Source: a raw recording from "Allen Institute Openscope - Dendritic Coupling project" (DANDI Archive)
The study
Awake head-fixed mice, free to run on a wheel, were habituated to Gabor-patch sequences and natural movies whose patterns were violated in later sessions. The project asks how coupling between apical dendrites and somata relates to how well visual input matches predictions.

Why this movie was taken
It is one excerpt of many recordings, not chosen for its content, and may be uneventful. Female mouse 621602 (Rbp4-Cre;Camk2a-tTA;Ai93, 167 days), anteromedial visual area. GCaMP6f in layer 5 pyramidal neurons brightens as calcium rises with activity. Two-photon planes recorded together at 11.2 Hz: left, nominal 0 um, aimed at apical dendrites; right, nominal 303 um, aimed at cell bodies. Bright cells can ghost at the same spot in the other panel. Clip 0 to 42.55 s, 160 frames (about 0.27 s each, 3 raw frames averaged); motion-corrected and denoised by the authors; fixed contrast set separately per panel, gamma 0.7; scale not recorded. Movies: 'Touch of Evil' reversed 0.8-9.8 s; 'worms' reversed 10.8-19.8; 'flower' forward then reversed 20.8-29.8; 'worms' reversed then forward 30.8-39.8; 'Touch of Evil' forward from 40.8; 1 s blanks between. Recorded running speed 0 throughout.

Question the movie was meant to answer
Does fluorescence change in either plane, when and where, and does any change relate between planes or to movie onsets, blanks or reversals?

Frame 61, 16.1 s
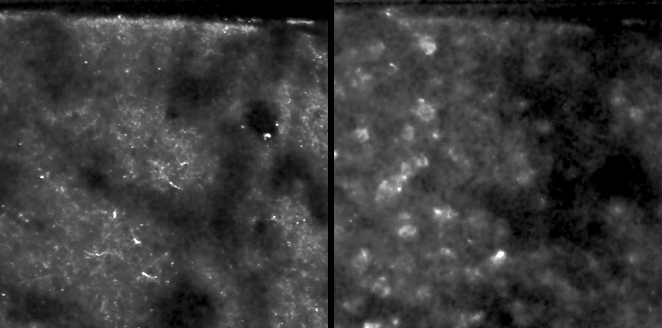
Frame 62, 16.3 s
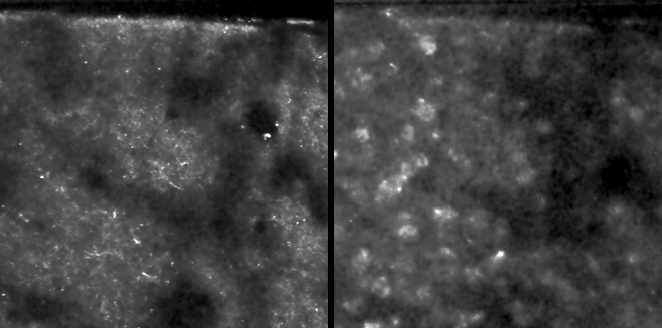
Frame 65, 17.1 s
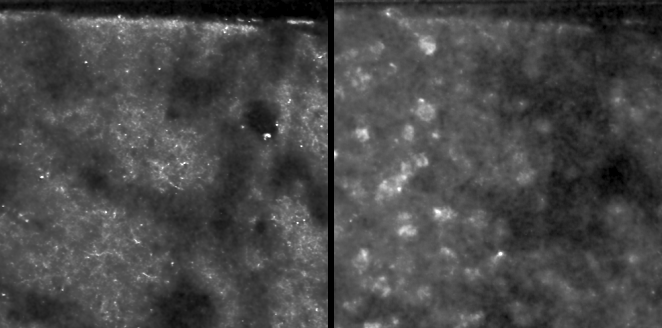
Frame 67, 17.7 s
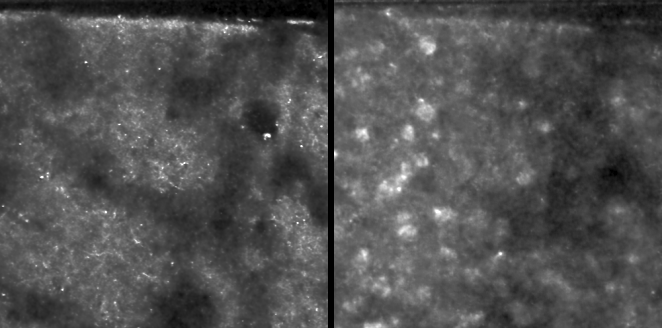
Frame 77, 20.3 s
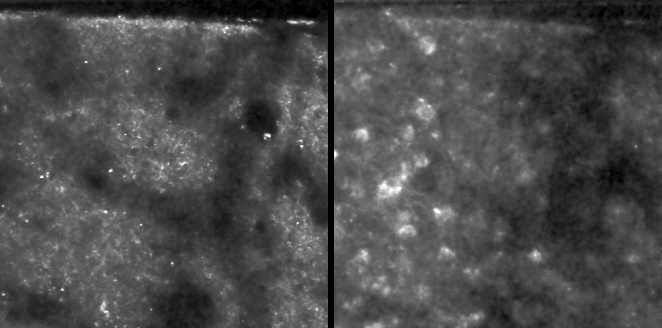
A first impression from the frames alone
One tuft-like set of apical branches repeatedly co-activates with one deep profile, in a graded way. Seen: the branches are weak at 14.5 s, strong at 15.3-15.8 s, strong at 24.1 s, and only two rise weakly at 39.3 s. The slender deep profile is bright each time and does not lie over the branches, so direct ghosting does not explain the match. Known: layer 5 tufts can be strongly coupled to their soma, and weaker bursts may fail to invade the tuft. Inference: one neuron's two compartments are probably being sampled, with tuft recruitment depending on burst strength. GCaMP6f is nonlinear, so apparent all-or-none branch recruitment could also be a detection threshold. No trunk is visible.

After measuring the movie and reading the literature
One deep neuron profile and its surface branches
A small bright spot deep in a mouse's cortex flashed whenever a scattered set of surface branches lit up together (3 of 3 times over two recordings), as if they are parts of one nerve cell, but most of the deep spot's flashes did not light up the whole set.

Layer 5 pyramidal neurons send a trunk to the surface, where it splits into a tuft. The first reader proposed that one deep profile and a set of surface branches are two ends of one such cell. No trunk could be traced, so this stays an inference.

The observation holds. Six scattered apical pieces rise together at 15.5 and 24.1 s (r 0.88-0.98), and the profile at (256,165) is active both times. It also has four other events that light at most two of the six branches.

Across three movies of this mouse, all 3 events that lit four or more branches coincided with a profile event, but only 3 of 24 profile events lit four or more. With branch positions fixed from this movie, the profile ranks first of 53 deep spots here, first of 46 three days earlier, and tied first of 45 a day later. Removing the crowded 24.1 s event leaves it clearly first. But removing the 15.5 s event drops it to fourth, removing both to third, and removing the single tuft event of the last movie to fifth. The earlier day is the firmest support (rigid-shift p = 0.002), although a second scoring method ranked the profile third there. I put one cell at about 70%. The dot-and-tail shape suggests a trunk, not a cell body.

The processing matters. Every movie opened, in both planes, shows a pedestal about 30 raw frames wide on each side of big events, so part of the weak tuft glow at 14.5 s, and probably that at 42.5 s, is not activity at that moment. Display clipping hides the profile's peaks, so I used unclipped pixels. Ghosts between planes exist but do not line up with the profile. Averaging three raw frames hides which end fires first. Excerpting leaves few events.

Grading is real in this clip: deep amplitude and tuft fraction share one rank order over six events. Yet at 14.5 and 39.3 s another deep cell matches the two responding branches about as well as the profile, so branch-specific recruitment may be mixing. Burst strength as the cause is not supported: rank order is also perfect a day later, on four events and mostly noise-level branches, but nine events three days earlier show no relation (rho 0.13-0.20).

The kind of result is known. Francioni et al. (PMC6974354) traced V1 neurons and found tufts that follow trunk and soma in an asymmetric way, with many deep events lost on the way up. What remains new is one probable pair in area AM, useful for the project's own question.

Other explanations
1. ANOTHER CELL owns the tuft and tends to fire with the profile (about 22%).
- For: at 24.1 s many deep cells fire. Box by box in the main movie (160,18) scores 0.81 to the profile's 0.80, and (276,213) ties at 164 d. A soma out of plane or frame cannot be excluded.
- Against: (160,18), (276,213), (252,112) and (112,91) are silent at 15.5 s, when the whole set flares. Edge cell (325,40) shares many events, but falls to r = 0.26-0.38 without 24.1 s. (276,213) scores 0.17 at 168 d.

2. SMALL EVENTS BELONG TO OTHER NEURITES (open). (157,185) fires at 14.5 and 39.3 s and matches the two responding branches about as well as the profile. The branch-by-branch part of the grading could be mixing in dense tissue.

3. OPTICAL CROSSTALK (about 3% for the main match). Ghosts exist, at the same position; the profile overlies no branch. At 164 and 168 d, deep pixels under the branches correlate -0.19 to 0.18 with it.

4. DENOISER (shown as a contributor; about 5% as the whole). It makes weak flat glow within 30 raw frames of large events. It does not explain branch-specific peaks at 14.5 or 39.3 s, or which deep spot matches.

5. DETECTION THRESHOLD of GCaMP6f: not separable from true failure of spread.

6. TWO OVERLAPPING DEEP STRUCTURES at the profile: event shapes correlate 0.72-0.95, so not excluded.

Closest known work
NEAREST, opened: PMC6974354 (Francioni et al. 2019). Same: sibling tuft branches r about 0.92; nearly all tuft events seen in soma or trunk; about 40% of somatic events lost before the distal tuft, mostly small ones, with some large transients also failing; a trunk event without its tuft is shown in Video 2 by caption; branch-specific events rare and small. Different: V1, sparse labelling, traced neurons, two planes imaged semi-simultaneously 170 um apart. What is left as new: one probable pair in AM, in dense Rbp4 tissue, about 300 um apart, matched by activity and cross-day position rather than tracing.

PMC10860604 (Gillon et al. 2024; passages opened): OpenScope, pattern violations, somata and dendrites of different neurons.

PMC13537764 (eLife 2026; passages opened): tuft versus soma encoding in frontal L5 cells; cites partly independent hemi-trees.

PMC11677229 and PMC7001879 (openings only): tuft-wide calcium spikes in barrel cortex. Beaulieu-Laroche et al. 2019 was met only as a citation.

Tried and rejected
- Clipped core trace for amplitude: replaced by never-clipped pixels.
- Deep spot (240,135), r 0.92-0.94 with the tuft: rejected as a ghost.
- Apical (252,115) and (247,75): rejected; they follow other deep cells at 24.1 s.
- (246,57): independent (r about 0.05).
- Circular-shift p values: not relied on; several cells pass through the 24.1 s event alone.
- Box-by-box scores: replaced by a fixed-position composite for all deep spots; both kept above because they differ.
- Strict 2-frame ranking of burst onset between planes: not attempted; three raw frames are averaged (0.27 s), so direction of spread is untestable.
- Stimulus link: not tested; the two full events fall in 'worms' reversed and 'flower'.
- A check failed and was redone; a check was refused at the search limit.
- That the denoiser is DeepInterpolation is recollection; searches did not find its paper.

